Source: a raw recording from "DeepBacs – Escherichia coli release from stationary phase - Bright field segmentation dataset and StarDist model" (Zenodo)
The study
The authors imaged live wild-type E. coli MG1655 (CGSC #6300) from an overnight culture on release from stationary phase. The collection provides images, hand-annotated masks and a trained StarDist model for segmenting bacteria in bright field.

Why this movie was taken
It is one of seven stage positions from one live-cell acquisition, all under the same condition, with no separate control. Single panel, greyscale bright-field transmitted light, one focal plane, 100x oil objective; no fluorescence or other marker. 20 frames at a nominal 2 min interval, 0 to 38 min from the start of imaging. 480 x 480 px at 0.106 µm per pixel by the authors' description (field about 51 µm); the file header says 0.158. The delay between release and the first frame, medium, mounting and temperature are unknown; no stimulus during imaging is recorded. Frames were stabilised with StackReg and centre-cropped, and contrast is fixed throughout. Focus varies across the field and between frames, changing how dark or sharp cells look. The dark smudge at upper left and recurring specks are probably dirt in the optics (inference).

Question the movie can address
What, if anything, changes in the size, shape, number or position of individual cells over these 38 min?

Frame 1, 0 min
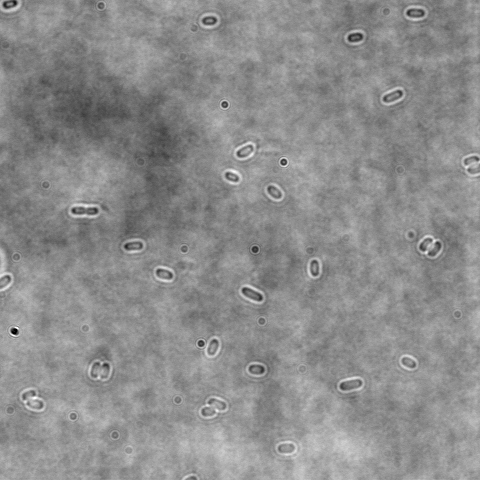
These are wild-type E. coli from an overnight culture, rod-shaped cells whose peptidoglycan wall sets their form. In growing E. coli, MreB-guided wall synthesis lengthens the cylinder at nearly constant width, and an FtsZ ring then directs septum formation at midcell. When nutrients run out, RpoS-dependent programs and reductive division leave short cells with few ribosomes. Fresh nutrients restart ribosome and wall synthesis after a lag that varies between cells. The movie asks whether individual cells elongate, constrict or separate within 38 minutes. Without a label, contrast comes only from refraction, so neither metabolic activity nor viability can be read directly.

The population now looks like one at or near stationary phase: sparse, short rods, mostly about 1.5 to 2.5 µm long by the authors' scale, with no microcolonies to indicate several rounds of growth here. In the close-up, one rod about 3 µm long has a clear midcell notch, so it is either in late division or two daughters still joined end to end; a single frame cannot show whether that septum is active or left from before. Several other cells lie in side-by-side pairs, possibly siblings that slid alongside each other or cells that settled together. Lengths will be the safer measure, since focus alters apparent width and darkness.

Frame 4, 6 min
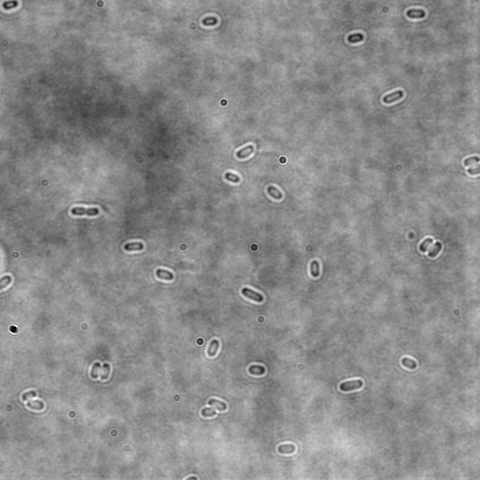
The cells are growing very slowly at most: the single rods lengthen by about 1.5% on average over these 6 minutes, roughly 0.03 µm each, too little to trust in any one cell but seen in nearly all of them. E. coli doubling every 20 to 30 minutes would lengthen by roughly 15 to 23%, or about 0.3 to 0.5 µm for a 2 µm cell, so fast growth is excluded. A small focus change could account for part of so slight a gain. Cells leaving stationary phase typically rebuild ribosomes and biosynthetic capacity before the wall extends quickly; that is probably happening here, but bright field cannot show it.

The notched rod keeps its midcell waist and its length of about 2.9 µm, so its septum is paused, slow, or already complete with the daughters still attached. The side-by-side pairs keep their contacts, and no cell swims or tumbles, so the cells are held in place. Most of the round specks shift together relative to the cells, which supports dirt in the optics rather than minicells.

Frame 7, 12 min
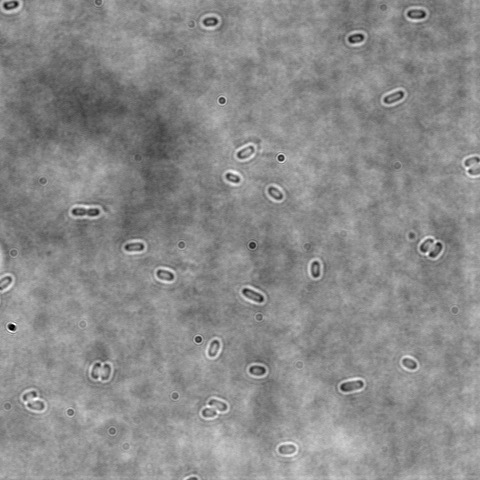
The cells keep elongating slowly, another 1.5% or so on average, which brings the mean gain since the start to about 3%. Growth with a 30-minute doubling time would have lengthened each rod by about a third in 12 minutes; the measured gain corresponds to a doubling time of roughly 250 to 320 minutes. Most of the rods share the small increase, so a little net wall insertion is probably under way in much of the population while ribosome rebuilding, unseen here, still limits the rate.

The notched rod has reached about 2.94 µm with its waist no deeper, so its two halves are lengthening slightly without visible septation. In growing E. coli, visible constriction usually progresses over 10 to 20 minutes; a stalled or very slow septum, or daughters still joined, fits better.

The faint dark spot beside one of the side-by-side pairs keeps its place relative to the cells, unlike the drifting specks, so it lies in the sample. It could be debris or an out-of-focus small cell.

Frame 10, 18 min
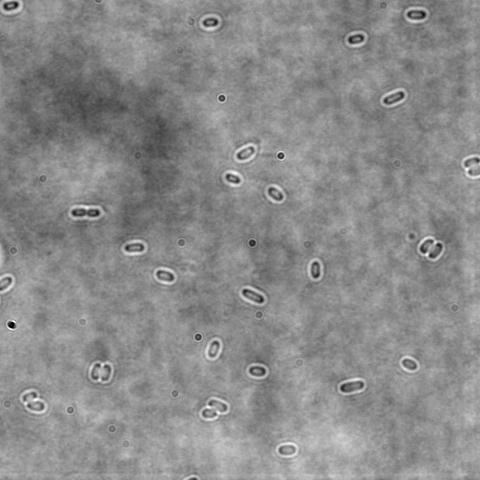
The cells continue to elongate slowly: the mean gain from 12 to 18 minutes is again about 1.5%, for a total near 4 to 5% since the start. The pace has stayed roughly level through these first 18 minutes, equivalent to a doubling time of about 250 to 320 minutes. Because most rods contribute, this looks like slow wall insertion shared by the population rather than a few early risers hidden among dormant cells. Their outlines also widen very slightly, which may be real swelling of recovering cells or a small focus effect.

The notched rod now measures about 3.0 µm. Its two halves remain joined and aligned, and its waist shows no more than a hint of deepening relative to the halves. It is therefore growing without clear progress in division, as a stalled or slow septum, or attached daughters, would do. The side-by-side pairs keep their contacts, and no cell lyses or detaches.

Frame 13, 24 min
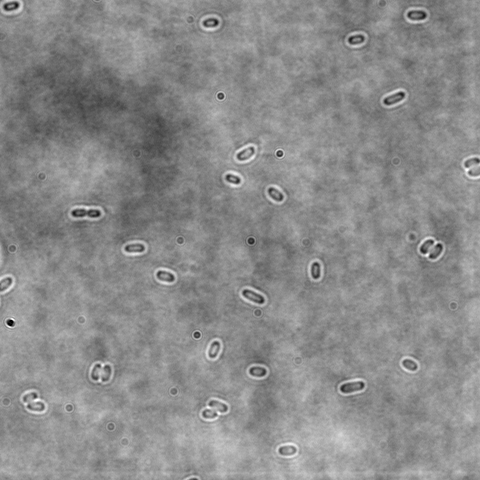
The cells are still far from fast growth, but slow elongation has accumulated to about 6 to 7% since the start, and every measured single rod is now longer than at 0 minutes. A cell that began growing at 15 minutes with a 30-minute doubling time would have gained about 23%, nearly 0.5 µm for a 2 µm rod, and no rod does so. Wall synthesis is thus active but slow across the population, as expected if ribosome and enzyme rebuilding, which bright field cannot show, still limits growth.

The notched rod reaches about 3.1 µm, and its halves now meet at a slight angle of roughly 5° where they had been straight. A small bend at the waist fits two halves growing on either side of a narrowed, flexible junction. This has now outlasted a typical constriction period in fast-growing E. coli, so the septum is either closing very slowly or was already complete. The paired cells keep their contacts, and no cell divides, lyses or detaches.

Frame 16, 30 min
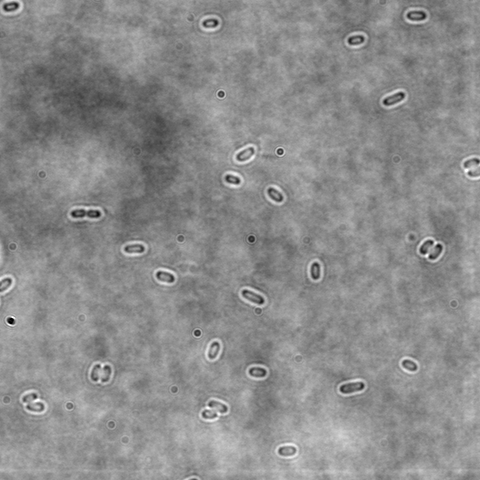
The cells are now elongating a little faster: all the measured single rods lengthen over this interval, by about 2% on average against about 1.5% per 6 minutes earlier, and the total gain is about 8 to 9%. The present pace corresponds to a doubling time near 190 to 200 minutes, still several times slower than fast growth. Fractional lengthening is the same for either reported pixel size.

A gradual rise of this kind fits early exit from lag. In other work on E. coli from 12-hour cultures, nearly all cells resumed growth at once in fresh rich medium but needed about an hour to reach full rate (PMC8858994). Low nutrients or a cool stage could also keep growth slow here, and neither is recorded.

The notched rod measures about 3.2 µm and keeps its slight bend. Its waist has not narrowed, but the halves have widened a little, so it looks somewhat more pinched. The side-by-side pairs stay in contact.

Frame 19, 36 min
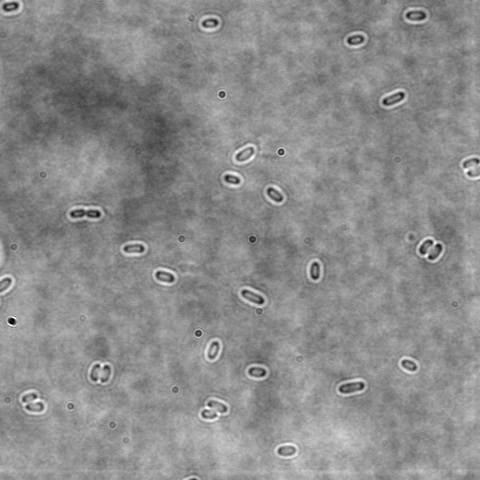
The cells elongate at their fastest pace so far, with every measured single rod gaining length and a mean of about 2.6% in 6 minutes, equivalent to a doubling time near 160 minutes. Since the start the rods have lengthened by about 11 to 12%, and their outlines have widened by a smaller amount, under 0.1 µm. The acceleration suggests that biosynthetic capacity is recovering, although no reporter shows it. Growth still falls far short of a 30-minute doubling time.

No single rod is an obvious early riser, and none is inert. Other work also finds nearly uniform, immediate resumption in young stationary cultures but more varied lag and non-growing cells in older ones (PMC8858994), so these cells may have starved only briefly; a shared slow medium or temperature would also make them alike.

The notched rod's halves stay joined, now bent by about 7° at the waist. The side-by-side pairs keep their contacts, though one cell of a pair has swung by about 5° against its partner's side, and cell number has not changed.

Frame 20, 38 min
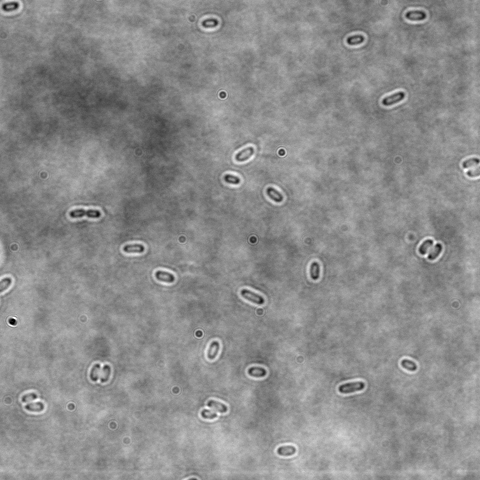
The cells add less than 1% to their mean length in these last 2 minutes, in line with the slow growth of the preceding interval but too little to judge alone. The cumulative change is clear: over 38 minutes the single rods lengthen by about 12 to 13% on average, or 0.2 to 0.3 µm, for a mean doubling time of about 215 to 235 minutes. That figure relies on the nominal frame interval and would shrink in proportion if the true interval were shorter.

The notched rod ends at about 3.2 µm by its dark body, from 2.9 µm, with its halves still joined and bent by roughly 10° at the waist. One short rod has pivoted by about 10° since the start, while cell centres hold their spacing to about 0.1 µm, so cells are attached but can turn slightly as they grow. The movie ends with no completed division, separation or lysis. The population was therefore probably leaving lag slowly, with wall extension under way and division not yet resumed. Longer imaging, or a ribosome reporter, would show whether the acceleration continues.

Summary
*E. coli* leaving stationary phase must rebuild ribosomes and metabolism before MreB-guided wall synthesis lengthens the rod quickly and FtsZ-guided synthesis builds a septum. Here the cells are already elongating, slowly and almost all together.

From 0 to 38 min, all 17 measurable single rods lengthen, by about 12–13% on average (most between 8 and 17%), or 0.2–0.3 µm. The mean doubling time is about 215–235 min, and growth speeds up, from about 250–320 min over the first 18 min to roughly 160 min by 30–36 min. Outlines also widen by about 8% (0.1 µm), which may be real or partly a focus effect. The notched rod goes from about 2.9 to 3.2 µm. Its waist keeps its width while the halves widen, and from about 24 min the halves bend at the junction, by about 10° at the end. The cells are probably in late lag or growing slowly, not dormant. No division, lysis or swimming occurs.

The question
Mostly answered. Size: every measured single rod lengthens, and longer rods gain more, as growth predicts and a constant optical offset does not. Other stage positions show the same 11–14% gain, including one where contrast fades, so a focus trend is unlikely to explain it. Shape: cells remain rods; the notched rod becomes relatively more pinched and slightly bent, but its waist does not measurably narrow. Number: about 30 cells, including those cut by the edge, with no division or loss. Position: centres hold their spacing to about 0.1 µm, while one short rod pivots by about 10° and one cell in the lower-left pair by about 5°. Growth cannot be attributed to release without a control.

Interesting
1. Elongation is widespread rather than confined to a few early risers, and it accelerates. In other work, MG1655 from 12-hour cultures also resumed growth at once and nearly uniformly in fresh rich medium, reaching full rate after about an hour (PMC8858994); growth here is much slower, so poor nutrients or a cool stage remain possible. Confidence that the rods lengthen is high; confidence in the cause is low. Image for longer in fresh and in spent medium, with fixed cells, which should show no gain.

2. The notched rod lengthens in step with its neighbours and bends at its waist without the waist narrowing. It may be two nearly separate daughters growing end to end, or a cell whose septum is closing very slowly. Confidence is low to moderate, because defocus can mimic a waist. Test with FtsZ-GFP, a membrane dye and a fluorescent D-amino acid, which would show whether septal wall is being made.

3. About ten cells lie in five side-by-side pairs. They may be siblings that slid alongside each other after dividing, or cells brought together during mounting. The arrangement is clear, but its origin is a guess. Mix two differently labelled strains before mounting: mixed-label pairs would indicate chance contact, whereas consistently same-label pairs would favour siblings.

